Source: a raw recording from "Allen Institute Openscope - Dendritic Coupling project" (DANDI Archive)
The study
Awake, head-fixed mice, free to run on a wheel, watch Gabor-patch sequences and natural movies while two depths of a visual cortical area are imaged together with a dual-beam two-photon mesoscope. The project asks whether coupling between apical dendrites and cell bodies depends on how well visual input matches predictions.

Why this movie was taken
It is one recording of many, not chosen for what it shows, so it may be uneventful. Male mouse 631188 (Rbp4-Cre;Camk2a-tTA;Ai93, 137 days old), primary visual cortex; GCaMP6f in layer 5 pyramidal neurons, brighter when calcium rises. Left panel: nominal 20 µm deep, aimed at apical dendrites. Right panel: nominal 300 µm, aimed at cell bodies. Contrast is fixed but set separately per panel; a bright cell can ghost at the same spot in the other panel. Habitual forward movies, with 1 s blank between: 'Touch of Evil' 0.8-9.8 s, 'worms' 10.8-19.8 s and 20.8-29.8 s, 'flower' 30.8-39.8 s, 'Touch of Evil' from 40.8 s to the end. Recorded running speed is 0 throughout. 160 frames over 44.41 s, each averaging 3 raw frames (10.7 Hz, so about 0.28 s), motion-corrected and denoised by the authors, which limits fast detail. Scale not recorded.

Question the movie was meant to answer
Does calcium signal change in either plane during the natural movies and blanks, where and when, and do the two planes change together?

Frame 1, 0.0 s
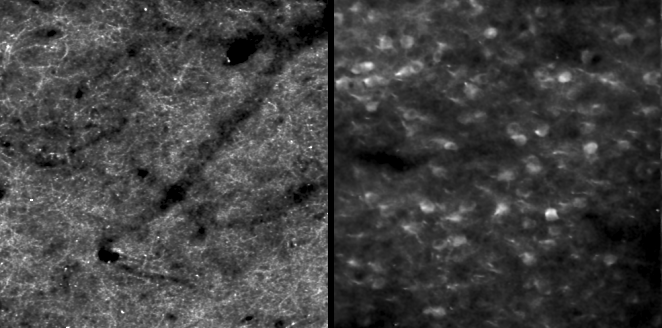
Layer 5 pyramidal neurons span the cortical depth. Their cell bodies sit deep and send apical dendrites up to layer 1, where the tufts branch and receive feedback and other long-range input, while the basal and perisomatic dendrites take more local and feedforward drive. In other work, somatic spikes propagating up the trunk and calcium spikes in the apical dendrite can link the two compartments, so tuft and soma may brighten together or apart. GCaMP6f reports calcium from either source but lags it by a few hundred milliseconds. The experiment asks whether familiar movies engage both compartments in this stationary mouse.

At this moment, just before the first movie, the superficial plane holds a dense felt of thin processes and bright puncta, probably tuft branches mixed with some axons, interrupted by dark blood vessels and their shadows. The deeper plane holds dozens of labelled somata, some with dim centres where the nucleus excludes the indicator, and short dendritic segments between them. A few somata are much brighter than their neighbours, but one frame cannot separate recent firing from high expression or focus. No tuft can be traced to a soma here, so any coupling must be judged from timing.

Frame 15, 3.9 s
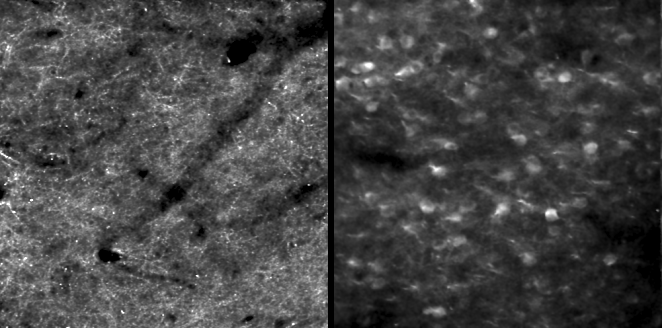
Individual layer 5 neurons fire sparsely and at different times, with no population surge when the familiar movie starts. One soma and its short processes flare at 0.6 s, before onset, so that burst was spontaneous; its processes clear within about half a second, but the soma still holds over half its peak signal at 1.4 s and takes seconds to recover. At 1.4-1.7 s several separate deep dendritic segments light up while a long straight branch and short segments near it ignite in the tuft plane, so both compartments take part early in the movie.

An upper-cluster soma then bursts at 2.8-3.1 s with no real tuft branch rising alongside. By 3.9 s a soma beside the deep vessel has brightened with its proximal processes, probably from a spike burst, and a group of branches at one edge of the tuft plane ignites in the same step. Shared input or back-propagating spikes could explain that, but one coincidence does not show coupling.

The brightest soma barely changes, suggesting high resting fluorescence, whereas another bright at the start fades by 0.6 s, consistent with calcium decaying after earlier firing.

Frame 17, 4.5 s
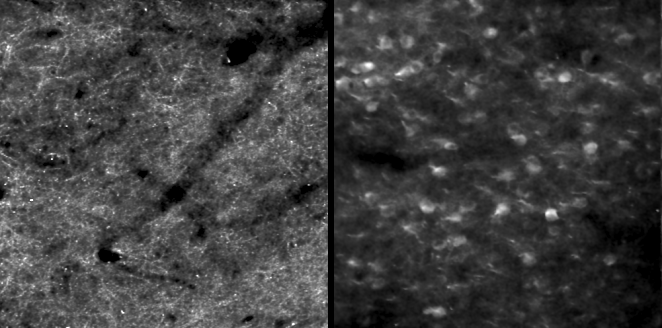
Calcium now falls in both planes, but faster in the tuft than in the soma. The group of branches at one edge of the tuft plane is brightest at 4.2 s, including a branched one, and keeps under a third of its rise by 4.5 s. Because these neighbouring branches rise and fall as a set, they probably belong to one tuft, or a few, sharing a brief regenerative event such as a dendritic calcium spike or back-propagated spikes, rather than receiving scattered synaptic inputs. Calcium then falls as pumps and buffers clear it, quickly in such thin processes.

In the deeper plane the soma beside the vessel also peaks at 4.2 s but still holds about half its rise at 4.5 s, and several dendritic segments fade. The active tuft branches and this soma lie at different positions in the field, so ghosting does not explain the match; the soma's own faint ghost is a separate patch. Shared onset and peak suggest linked activity, but one event cannot separate one neuron from two cells driven together. Most other somata and the rest of the tuft felt barely change while the movie continues.

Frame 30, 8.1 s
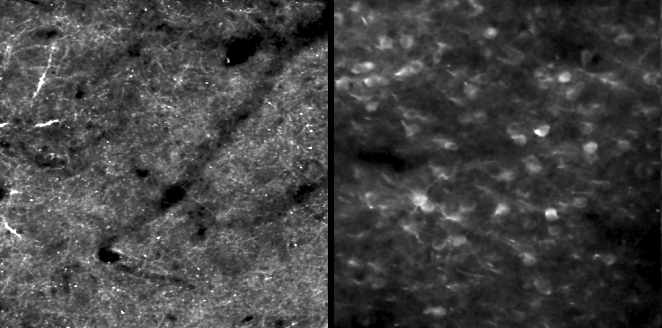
After about a second and a half of quiet, layer 5 cells become active again in both planes, mid-movie with no onset or blank to trigger it. Before that pause the vessel-side soma fired once more at 5.0-5.3 s, as brightly as at 4.2 s, yet no tuft branch rose with it, so one cell's bursts need not all come with the branches that accompanied the first. It was fading by 6.1 s.

At 8.1 s a previously inconspicuous soma below the deep vessel flares and its dendrites appear radiating around it, as expected if a spike burst drove calcium entry through the soma and proximal arbor. A second soma, beside a resting pair, was already faintly brighter at 7.0-7.5 s and then becomes intense, perhaps a few spikes building to a burst.

In the tuft plane, several separate branches along one edge ignite in the same step as the soma below the vessel, bright over long stretches. That favours a regenerative event, or spikes invading one or a few tufts, over isolated synaptic input. Ownership and the order within this step are unresolved.

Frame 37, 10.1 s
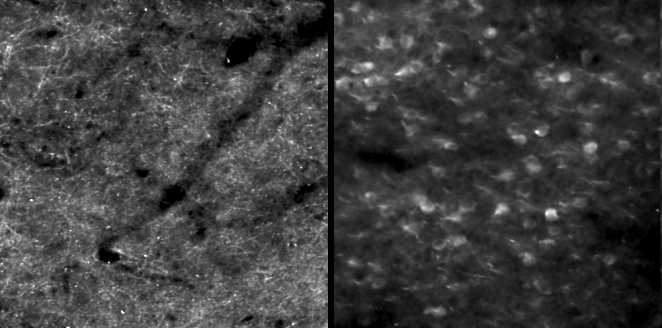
The burst peaks and clears in both planes with closely matched timing. The soma below the deep vessel is brightest at 8.4 s, while its thin dendrites were sharpest at 8.1 s and are already fading, so the late somatic rise may reflect slower indicator filling of a thick compartment as much as further spiking. The edge tuft branches are still bright at 8.4 s, halve by 8.7 s and keep about a quarter of their rise at 8.9 s, when the soma still holds about half of its own. That is expected because thin processes have more membrane per volume to extrude calcium. The match supports shared drive or spike invasion of a tuft, but does not identify an owner.

Another branched tuft process, at a distant edge, lights up at 8.4-8.7 s and is gone by about 9.2 s, so tuft activity is not confined to one patch. The soma beside the resting pair brightens again around 9.2 s, and two small neighbouring somata near the persistently bright one flare at 9.2-9.5 s and fade by 10.1 s with no obvious tuft partner in view. The blank starting at 9.8 s has so far evoked no visible population response.

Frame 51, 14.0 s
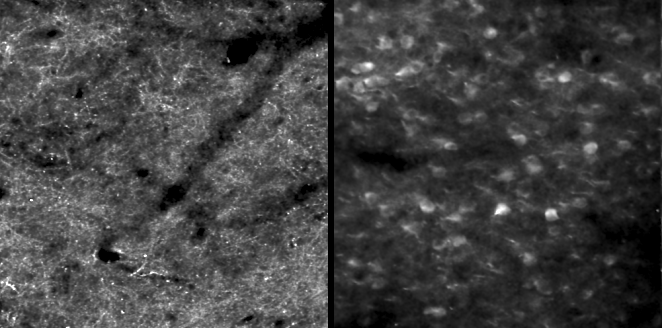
Layer 5 cells stay quiet through the blank, then the soma below the deep vessel fires again at 11.2 s, about 0.4 s into "worms". The edge tuft branches that lit with it at 8.1 s reignite in the same step, and both are weaker this time. The long upper branch of that set responds least. A repeat in the same soma and the same branches makes this the strongest soma-tuft candidate so far: either spikes invading this cell's own tuft, or two cells driven together twice.

The branches are nearly gone by 11.7 s, just as a soma in the far upper cluster bursts, with a ghost patch above it, and a short deep process brightens. The central angular soma jumps at 12.8 s, then decays steadily through 14.0 s, so it fired one burst with no sustained firing.

At 14.0 s a forked tuft process beside a superficial vessel ignites along its length with a separate edge process. A small deep profile in the upper cluster, already rising at 13.7 s, peaks in the same step and is a better match than the angular soma, whose burst came over a second earlier. Different field positions rule out a ghost.

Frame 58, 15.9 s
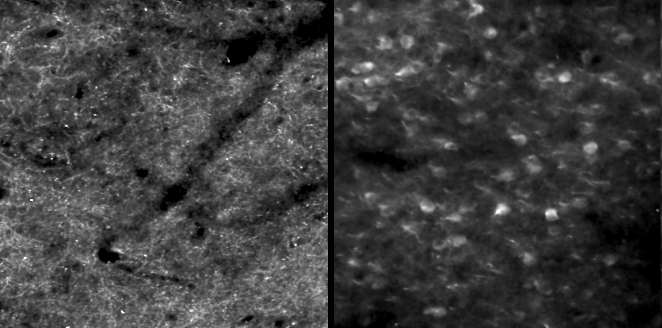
Layer 5 cells continue to fire one after another during "worms", as brief local events with no population surge. The forked tuft process is still bright at 14.2 s and back near baseline by 14.5 s, and its edge companion mostly clears, consistent with one short regenerative event or spike invasion. In the far upper cluster a long thin deep process peaks at 14.2 s, one step after the small profile at its end peaked with the fork; they may be one cell, though nothing traces it to the tuft.

A compact deep profile, either a small soma or an apical trunk cut end-on, ignites at 14.2 s, peaks at 14.5 s and takes over a second to fade, as expected for a thicker compartment that clears calcium slowly. Tuft branches toward the upper edge brighten at 14.2-14.5 s with it, and a second compact profile nearby is brightest at 15.1 s. At 15.4 s a short tuft segment and a soma at the deep plane's edge start rising in the same step, and both peak at 15.6 s. They share timing, so which compartment led is not resolved.

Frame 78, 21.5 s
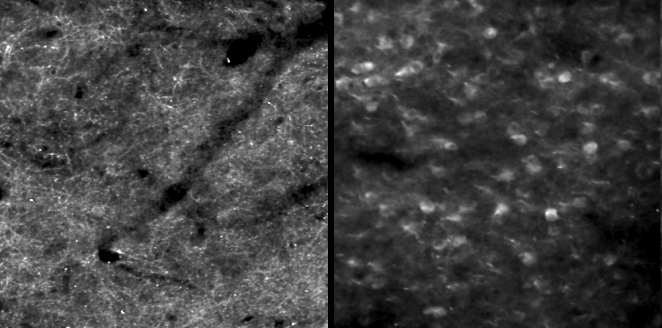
Layer 5 cells return to a quiet state through the rest of "worms", and neither the 19.8 s blank nor the repeat of the movie at 20.8 s has produced a population response by 21.5 s. The soma at the deep plane's edge that flared at 15.6 s is near baseline soon after, as its calcium is cleared. At 17.0-17.3 s a short deep process and a small tuft segment, both at field edges, flare in step, and faint deep processes join at 17.3 s. The clearest somatic event is one cell in the far upper cluster, rising at 17.3 s, brightest at 17.6 s and dimmer by 18.7 s, probably a brief spike burst; it is the same cell that burst at 2.8-3.1 s and 11.7 s. The central angular soma declines gradually, clearing the load from its 12.8 s burst.

No tuft branch ignites along its length with the upper-cluster burst; a faint patch above that soma is its ghost. Somatic activity therefore need not have a visible tuft partner, although its tuft could lie outside this thin plane. Around 20.7-20.9 s a deep profile at the far edge and a thin tuft process brighten together, weakly and briefly.

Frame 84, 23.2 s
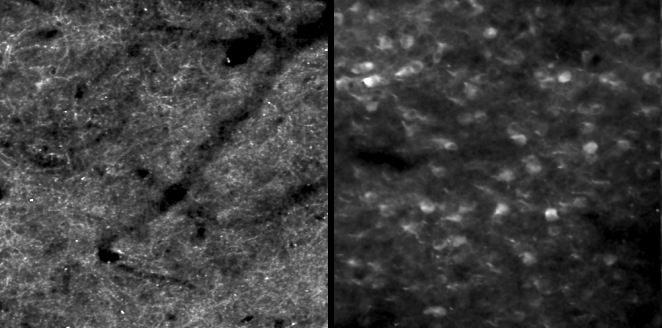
A single layer 5 neuron in the far upper cluster fires a strong burst while its neighbours stay near baseline, so even adjacent cells are recruited independently. Its soma jumps from resting brightness at 21.8 s to intense at 22.1 s, peaks around 22.3 s and is still above baseline at 23.2 s. That is the fast rise and slow decay expected when spikes load a large soma with calcium that is then gradually cleared.

A patch in the superficial plane brightens and fades in step, but it is compact, soma-shaped and at almost the same field position, so it is most likely this cell's ghost and not evidence for tuft coupling. No real branch ignites along its length.

The burst comes about 1.3 s into the "worms" repeat. A soma of this cluster also burst about 0.9 s into the first showing, but it was a neighbour: that cell is silent now, and the present cell was silent then. Neither therefore responded reliably to this movie segment, and spontaneous or state-dependent firing fits as well as visual tuning.

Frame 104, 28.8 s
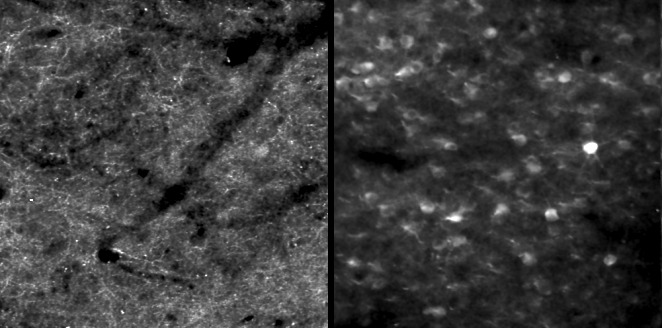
Two distant layer 5 neurons burst one after the other, and each burst comes with its own set of tuft branches in the same order. The soma below the vessel region starts rising at 27.1 s; a long thin process beside a superficial vessel and a few short branches brighten from 27.1 s and peak at 27.4 s. The soma nearer the deep plane's edge jumps at 27.7 s, calcium filling several radiating dendrites; only then do branched tuft segments around its field position ignite, peaking at 27.9 s. The somata between them stay at baseline.

Each soma also leaves a round ghost in the tuft plane, but the branches do not follow the deep dendrites, so they are real. Two matched onsets in sequence are hard to explain by one shared drive and favour spikes invading each cell's tuft, or a calcium spike spanning soma and tuft; neither path is traced, and soma and tuft are not separated in time.

By 28.5-28.8 s the branches are nearly gone and the somata remain bright, again consistent with faster clearance from thin processes. Earlier, around 26.0-26.3 s, two other somata brighten briefly. No comparable pair was seen at this time in the first "worms" showing.

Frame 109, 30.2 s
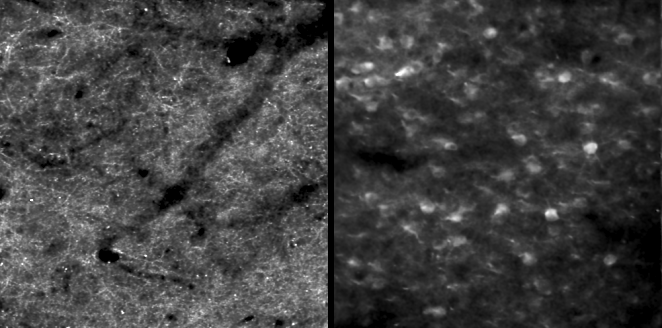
The two layer 5 neurons that burst before 28.8 s now recover together, with no sign of renewed firing. The soma near the deep plane's edge dims from 28.8 to 30.2 s but remains above its neighbours, while its radiating dendrites fade almost into the background. The second soma looks dimmer earlier mainly because the first overfills the display; their unclipped ghosts in the tuft plane have fallen to comparable fractions by 28.8 s, about 38% and 30%. Similar clearance is the simpler reading, with no need for a different time of last firing. The squarish soma between them barely changes. A distant edge soma that fired around 28.5 s also fades.

In the tuft plane no branch ignites along its length while these somata decay; the processes active with the bursts had already cleared. This is the slow somatic tail that outlasts a shared event.

The blank at 29.8 s brings no population response. One elongated upper-cluster soma jumps between 29.9 and 30.2 s, inside the blank, and a patch at its tuft-plane position is probably its ghost. An offset response is possible, but a single cell that was already moderately active could equally have fired spontaneously.

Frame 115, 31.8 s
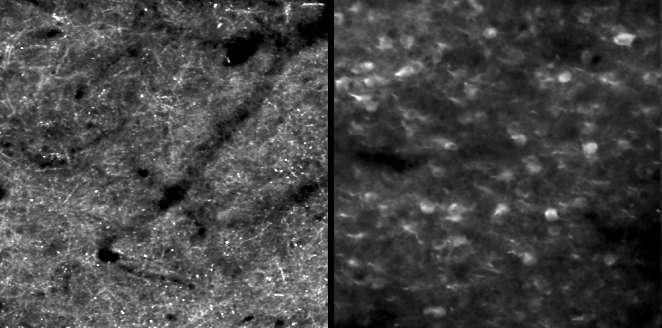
Layer 5 processes in superficial cortex now show their first widespread activity. It emerges by 31.3 s, about half a second after "flower" begins, and spreads by 31.6-31.8 s as many scattered puncta brighten. They could be boutons of layer 5 axons, including feedback from other areas, or spines receiving shared input. The steady vessels and surrounding felt argue against a large focal shift, but an unrecorded arousal change or slight axial motion could contribute, and one onset cannot prove stimulus drive.

One tuft-like segment near the lower edge brightens at 31.3 s, peaks at 31.6 s and dims by 31.8 s, while separate edge segments join at 31.6-31.8 s, suggesting local dendritic events or spike invasion.

Deep responses remain selective: a short process at the deep plane's edge and another in the upper cluster flare around 31.6 s, and a soma far across the field becomes intense at 31.8 s. Most somata stay near baseline, so broad superficial activity does not require an equally broad somatic burst. The elongated soma had peaked around 30.4 s and was fading before this onset.

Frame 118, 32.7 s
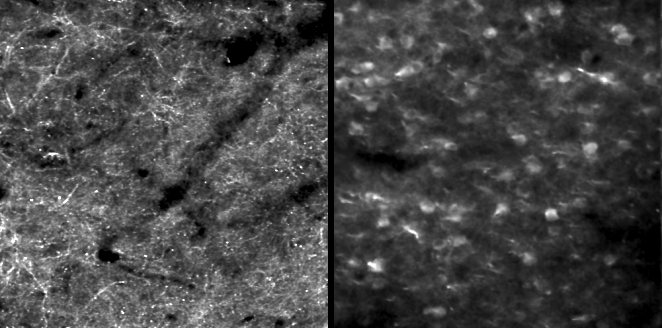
Layer 5 activity adds whole dendritic branches to the scattered puncta, recruited region by region about 1-2 s into "flower". In the tuft plane, a cluster near one lower corner and a separate branch across the field ignite by 32.1 s. The cluster fades first, while the other branch stays bright through 32.4 s. By 32.7 s branches along the opposite edge and around the opposite lower corner are lit, and the first puncta have dimmed only modestly. This sequence suggests separate dendritic events or spike invasions on a lasting shared drive, rather than one synchronous tuft surge.

Deep cells are also staggered. A soma near the edge flares at 32.1 s, peaks at 32.4 s and is dimming by 32.7 s, while the soma that was intense at 31.8 s fades and its close neighbour starts to rise at 32.7 s. One long dendrite brightens at 32.4-32.7 s, and a short diagonal one and a few upper-edge profiles rise last.

Both planes are therefore more active together, but the edge tuft brightens after the soma nearest its field position, so a single shared burst is not shown. Arousal or common visual input remains possible.

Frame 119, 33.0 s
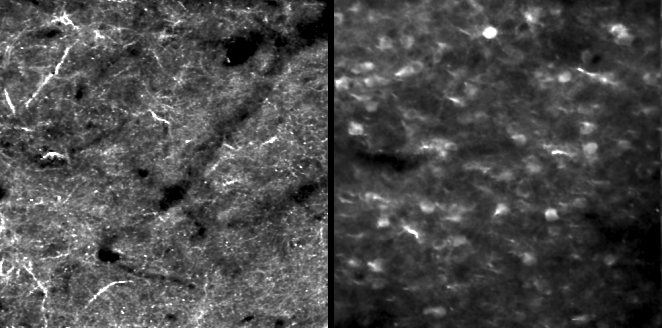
Layer 5 neurons now show the broadest simultaneous activation so far, about 2.2 s into "flower", in both planes within one step. In the tuft plane, a long straight branch, a curved one and mid-field branches, at a third to just over a half of their height at 32.7 s, become intense along their lengths, as does the lower-corner cluster lit since then. The puncta do not rise further and the felt gains only slightly, so these are probably dendritic calcium spikes or spike invasion of several tufts, driven by shared visual, feedback or arousal input.

In the deep plane one soma near the upper edge jumps to intense, and at least four other cell-sized profiles, several already rising at 32.7 s, peak with it, along with short, separated dendrites. Most somata still stay near baseline. The upper part of the field, nearly silent until now, is recruited in both planes in this same step.

The planes therefore intensify together at population level, though no tuft-soma pair or leading compartment is resolved. Most of the lit branches lack a matching deep profile, so ghosting cannot explain the surge.

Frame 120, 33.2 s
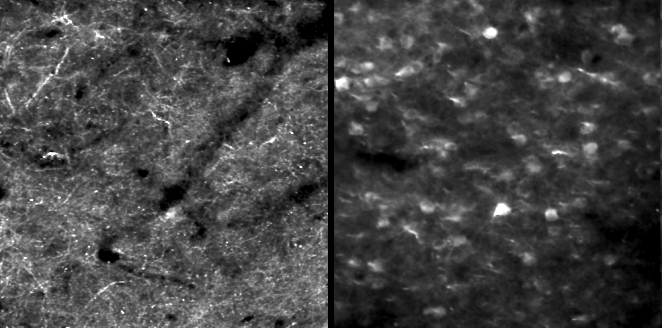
The surge proves brief: within one step calcium falls in nearly all the recruited layer 5 branches and in most of the deep cells that peaked with them, while two other somata fire. The lower-corner cluster sinks most, and the long straight, curved and mid-field branches keep their outlines but retain only about half to two thirds of their rise. This shared fall supports short, near-synchronous dendritic spikes or spike invasions that have ended.

Deep cells follow: several somata that peaked at 33.0 s also retain a little over half their rise, and short dendrites dim too, including the diagonal one, so this event ends in both planes together. The upper-edge cell loses less. A central angular soma, just beginning to rise at 33.0 s, becomes intense and another at the field's edge brightens, probably from new spike bursts. A patch beside a superficial vessel appears at the central soma's field position, so it is most likely its ghost.

Only these late cells diverge from the tuft. Tuft drive could have triggered their bursts, but no branch is linked to either cell, so separate recruitment during "flower" is equally plausible.

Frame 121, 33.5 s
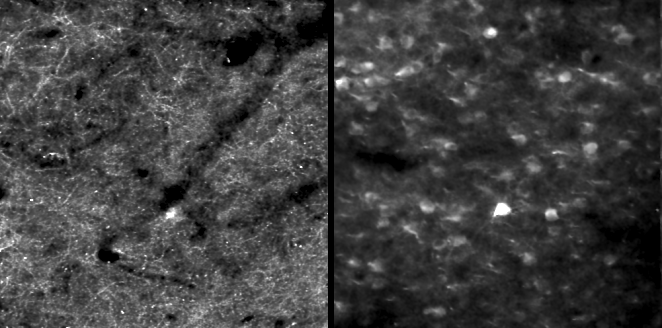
Layer 5 dendrites finish clearing the calcium from the "flower" surge, while one neuron keeps firing. In the tuft plane, the long straight branch, its steep neighbour at the edge, the mid-field branch and the process along a vessel all fade further, each along its whole visible length. No new branch ignites, so the tuft drive has probably stopped, and the recruitment lasted well under a second even though the movie continues.

The deep plane mostly follows. Several short dendrites sink toward background, the upper-edge soma dims but stays above its neighbours, and the edge soma that brightened at 33.2 s is already fainter, suggesting only a short burst. The central angular soma instead grows brighter, probably from continued spiking, though indicator lag could add to the rise. The patch at its position beside the superficial vessel intensifies in step, strengthening the ghost reading. With no real tuft branch rising alongside it, this cell's late burst shows no visible coupling.

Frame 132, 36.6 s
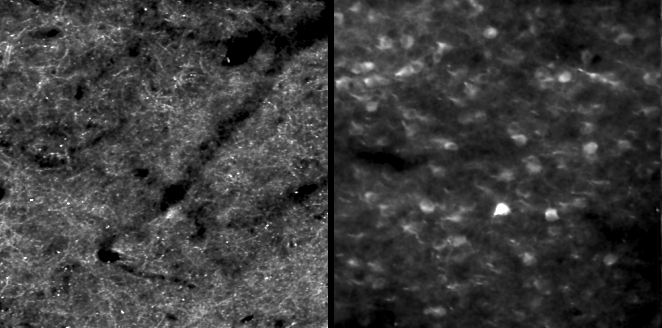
Layer 5 neurons settle for about two seconds, then a small subset fires again mid-"flower", without another broad tuft surge. The central angular soma loses calcium gradually from 33.5 s to about 35.2-35.5 s, while the upper-edge soma fades steadily. From 35.8 s the angular cell jumps again; at 36.0 s it is intense with fine proximal processes visible, and by 36.6 s its ghost has lost about half of its new rise, so it probably fired one second, brief burst.

Recruitment is staggered: an upper-cluster soma brightens first, at 35.5-35.8 s, and is fading by 36.6 s. A long deep dendrite, the one active at 32.4-33.0 s, flares again at 36.0-36.3 s and has lost about half of that rise by 36.6 s, while a small soma and process beside the deep vessel, brightest at 36.0 s, have nearly cleared.

In the tuft plane, the patch at the angular cell's position fades and returns with it, further supporting a ghost. Only scattered puncta and short segments brighten around 36.0 s, so weak shared input is possible, but this renewed somatic firing has no clear tuft partner.

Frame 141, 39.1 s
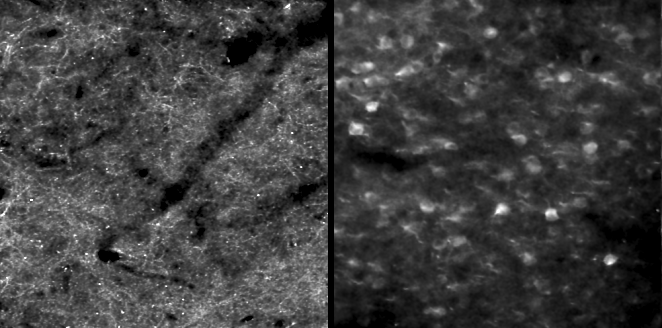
Layer 5 neurons quieten for about two seconds, then a few widely separated cells fire near the end of "flower", with no visual transition at that moment. The central angular soma loses calcium steadily from 36.6 s to 38.5 s, so its second burst has probably ended, and the patch at its position in the tuft plane fades with it, as a ghost should. The long deep dendrite also sinks away, and a thin deep process flares only briefly around 37.4 s.

By 39.1 s, two neighbouring somata beside the deep vessel are bright, one of them barely visible at 38.5 s, as expected after a spike burst. A distant soma near the opposite edge, slightly brighter by 38.5 s, becomes intense, and a process along the vessel brightens weakly.

In the tuft plane, short segments at two edges and scattered puncta brighten by 39.1 s, away from these somata's field positions. Weak shared drive is possible, but no broad tuft surge or tuft-soma pair appears.

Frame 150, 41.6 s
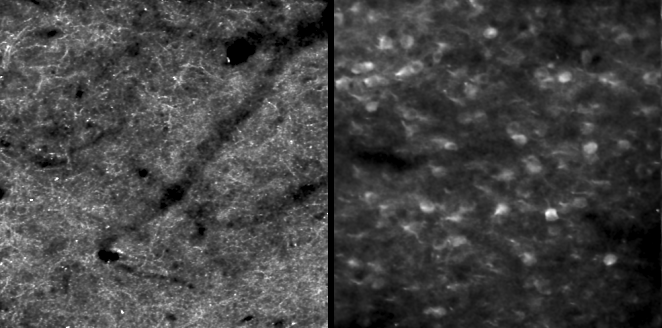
A layer 5 tuft fires a brief, strong event around the end of "flower", and a deep soma rises close behind it. Several separate branches beside a large superficial vessel are lit by 39.7 s, brightest at 39.7-39.9 s, fading by 40.2 s and almost in the felt by 40.8 s. Their shared rise and fall suggests one tuft weaving through the plane, with a calcium spike or invading somatic spikes. No deep profile matches their shape, so they are not ghosts.

A deep soma near this part of the field begins to rise at 39.7 s, is brightest at 39.9-40.2 s with a thin process below it, and then decays; a short deep process also flares at 39.7 s with the branches. The soma is a plausible owner. Its lag of about one step could mean tuft-first drive, but slower indicator kinetics in a thick soma would look the same.

The somata beside the deep vessel are already fading, and the process along that vessel peaks at 39.4-39.7 s. Frame averaging blurs whether the 39.8 s movie offset contributed.

"Touch of Evil" onset brings no population response by 41.6 s; only the distant edge soma fires again, weakly.

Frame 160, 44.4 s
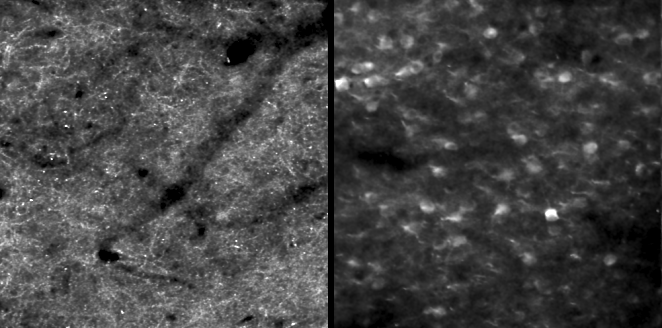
Layer 5 neurons resume staggered firing about 2 s into the "Touch of Evil" repeat, with one brief tuft event and no population surge. The upper-cluster soma that burst at 22.1 s fires again, jumping at 42.7 s, brightest at 43.0 s and decaying slowly afterwards; a compact tuft-plane patch at its position is its ghost.

A tuft branch beside a superficial vessel ignites at 43.3 s, peaks at 43.6 s and is almost gone by 44.1 s. The distant edge soma rises with it at 43.3 s. The squarish soma, steady until now, jumps only at 43.6 s with dendrites radiating around it, and the soma that burst at 27.4 s joins in the same step; the squarish cell's ghost appears at its own position. The branch therefore started before those two, but no soma owns it on this evidence, and the central angular soma stays at baseline.

By 44.1-44.4 s another upper-cluster soma ignites, and so does the soma beside the deep vessel. That cell fired 3.1 s into the first showing and now again 3.3 s in, more weakly and without its earlier tuft partner. This is the clearest hint of stimulus-locking, though one repeat could be chance.

